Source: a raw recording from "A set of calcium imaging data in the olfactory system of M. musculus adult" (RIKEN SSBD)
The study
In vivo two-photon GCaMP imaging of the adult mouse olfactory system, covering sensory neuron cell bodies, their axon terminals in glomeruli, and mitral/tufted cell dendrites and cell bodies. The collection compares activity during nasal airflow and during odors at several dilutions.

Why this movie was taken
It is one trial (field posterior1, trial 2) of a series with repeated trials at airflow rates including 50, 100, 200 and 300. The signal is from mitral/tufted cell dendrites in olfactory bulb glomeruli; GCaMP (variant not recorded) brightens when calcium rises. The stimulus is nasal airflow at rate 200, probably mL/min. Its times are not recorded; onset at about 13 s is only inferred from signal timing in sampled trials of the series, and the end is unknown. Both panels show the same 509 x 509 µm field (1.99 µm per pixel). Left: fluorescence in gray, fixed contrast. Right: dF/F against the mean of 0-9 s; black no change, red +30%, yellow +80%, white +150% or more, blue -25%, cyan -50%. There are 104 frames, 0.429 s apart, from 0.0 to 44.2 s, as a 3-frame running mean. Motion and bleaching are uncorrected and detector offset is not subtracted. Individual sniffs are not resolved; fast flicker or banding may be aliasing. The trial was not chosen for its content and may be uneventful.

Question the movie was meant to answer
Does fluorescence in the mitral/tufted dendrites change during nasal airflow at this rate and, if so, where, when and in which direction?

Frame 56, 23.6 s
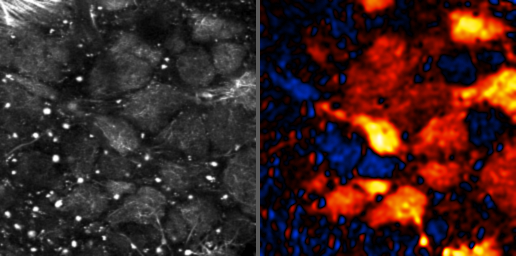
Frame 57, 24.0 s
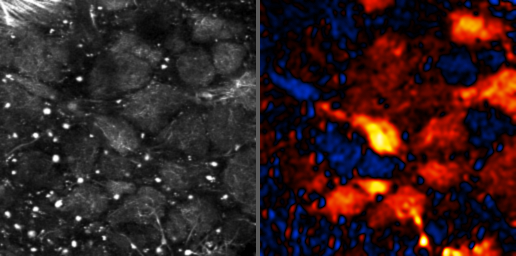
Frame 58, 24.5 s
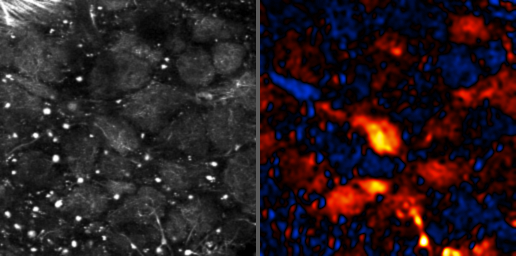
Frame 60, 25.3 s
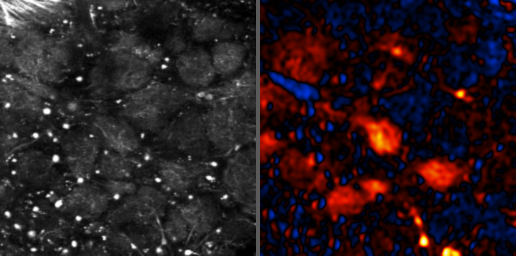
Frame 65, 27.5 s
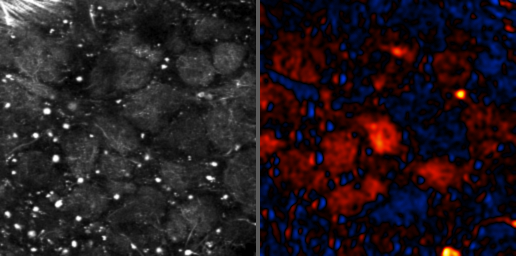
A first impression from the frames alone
A single cell-like structure gains calcium while its tuft collapses. Seen: the spot climbs from about 55% to 105% above baseline by 24.5 s while the adjoining tuft falls towards baseline, then both process and spot decay by about 27 s. Raw frames also show downward processes brightening at 15.0-17.6 s, and the spot is moderately raised through the response, so the unit is probably active during flow and more active at its end. The notes report recurrence in three repeats. Inference: release from inhibition, input from another glomerulus, or an offset-driven juxtaglomerular cell.

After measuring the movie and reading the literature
One bulb cell fires again when airflow stops
In a mouse olfactory bulb, one cell-like body brightens when nasal airflow begins and again about when it seems to stop, while the neighbouring glomerulus darkens; this happened in all four high-flow recordings and, more weakly, in one at lower flow, but not in one at the lowest flow.

The limits come first. This is one unit in one field. Flow duration was not varied, no z-stack or fill exists, and nothing here tests inhibition. What is solid is a repeated second calcium peak; its trigger, cause and wiring are not.

When air starts to flow, a large glomerulus near the bottom of the field lights up and stays partly lit for about ten seconds. A thin process runs from its edge to a pear-shaped body about 10 µm wide. The first reader saw this body brighten while the glomerulus darkened, and that is correct. The body first peaks at 15.4 s, about a second after the tuft, sags by about half, then climbs again to its first height by 24.5 s, as the tuft above falls from 1.56 to 0.35 dF/F. The reader missed how strong the onset peak was.

The second peak occurs in four of four movies at flow 200 or 300, with rises of 0.78 to 1.39 against resting changes of at most 0.19. It is smaller in the one movie at 100 (0.40) and missing in the one at 50 (-0.01), where the body still answers the onset but the tuft is silent by 18 s. The body was relocated in each movie from its onset response, so its position was not chosen by the effect. Subtracting the local surround leaves it. Landmarks hold still and nothing saturates. Running averages soften timing but cannot add a peak, and it remains when they are undone.

A delayed copy of the tuft cannot explain the rise at 200 or 300; at 100 it explains over half. The process rises too, but weakly in two movies. Whether the cell belongs to this tuft is open: a process-like component extends into it, yet branch regions there only decay more slowly and never rise. Release from inhibition, intrinsic rebound and late drive from elsewhere all fit. The last gains weight because some silent glomeruli and other spots brighten after flow. Such rebounds are rare here: 4 of 170 local maxima, two of them this unit.

The nearest paper I opened, PMC3578271, already shows juxtaglomerular OFF transients to odours and proves the offset trigger by varying duration. PMC4219419 reports occasional mitral off-responses. What is left is a case: plain airflow, two peaks in one unit, dependence on flow, beside a tuft that only switches off. The probable source paper could not be read, so even that is provisional. Longer and shorter flows, and a filled cell, would decide it.

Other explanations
1. Late excitation from elsewhere: another glomerulus, or breathing after flow (about 25%). For: left-hand glomeruli, silent or slightly suppressed in flow, rise to about +0.2 at 25.3 s; other hot spots peak at 25.3-26.6 s; no net rebound in the branches in the tuft. Against: the unit peaks earlier, at 24.5 s. Not excluded.
2. Cell-intrinsic rebound, or relief from adaptation or depolarisation block (about 20%). For: sag in flow, rebound only after sustained drive. Not separable here from synaptic disinhibition.
3. Delayed or smoothed copy of the tuft (under 2% at 200-300). Fails the filter test. At 100 the filter gives 0.27 of 0.43, so 100_1 is weak evidence.
4. Motion, focus or neighbouring-spot contamination (under 2%). Landmarks steady; surround subtraction leaves it.
5. Fixed clock time rather than flow end (about 5-10%). The peak is at 24.5 s in every movie that has it, because duration seems not to vary. Absence in 50_3 shows clock time alone is not enough, but does not prove an offset trigger.
6. Sensory-neuron input at offset to this glomerulus (under 5%). The tuft average has none.

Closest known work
PMC3578271 (opened, passages read): nearest. Juxtaglomerular cells with OFF calcium transients whose latency follows stimulus duration; 3% of responding cells. Same: two-photon offset transient in such cells in the mouse. Differs: odour, synthetic dye, durations varied; the passages read do not describe a cell with both peaks. Left as new: plain airflow as stimulus, both peaks in one unit, dependence on flow, and the opposite course of the adjoining tuft.
PMC4219419 (opened, passage read): mitral cells occasionally show off-responses, rare in glomerular interneurons. Odour; no matched tuft.
PMC5890244 (opened, passages read): sister mitral/tufted cells of one glomerulus differ in timing. Spikes, odour; no offset passage found.
PMC8059884 (opened, passages read): varied glutamate input to mitral/tufted dendrites; cites mitral rebound discharges (that paper not opened).
PMC12506969 (opened, passages read): airflow processing in the bulb; no offset passage seen.
PMC5719977 (opened): no match for offset or rebound.
PMC6596515 (airflow patterns in the bulb): could not be opened.

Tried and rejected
Measurements against or limiting the reading:
- Branches in the tuft: net change -0.80 to -1.54 in 4 of 4 high-flow movies. A rebound inside the tuft is rejected.
- Process rebound under 3 SD in fixed windows in 200_3 and 100_1.
- At 100, a filtered tuft trace explains over half of the rebound.
- Surround beside the unit rises about 0.1 after flow; too small to explain the body.
- Not a general feature: of 170 automatically found local maxima (not cells), 4 rebounded in all four high-flow movies. Two are this unit (body and process); the others are a spot recovering from suppression (123,170) and a left-hand glomerulus (38,60). Hot spots (137,50) and (201,94) also have late peaks in the mean but did not emerge from that test, so its count depends on its thresholds and search window.
Artefacts rejected: drift about 0.1 px between late flow and rebound; ten landmarks within about 11%; no saturation in the ROIs; no repeated frames.
Processing: the 3-frame running mean blurs timing by about 0.4 s but cannot create a second peak; undoing it keeps the peak. dF/F scaling cannot create it, as it is present in undivided, surround-subtracted intensity. A single plane could make two overlapping structures look like one cell. Excerpting: 1 movie at 300, 100 and 50 each; 200_4 and 50_4 not opened.

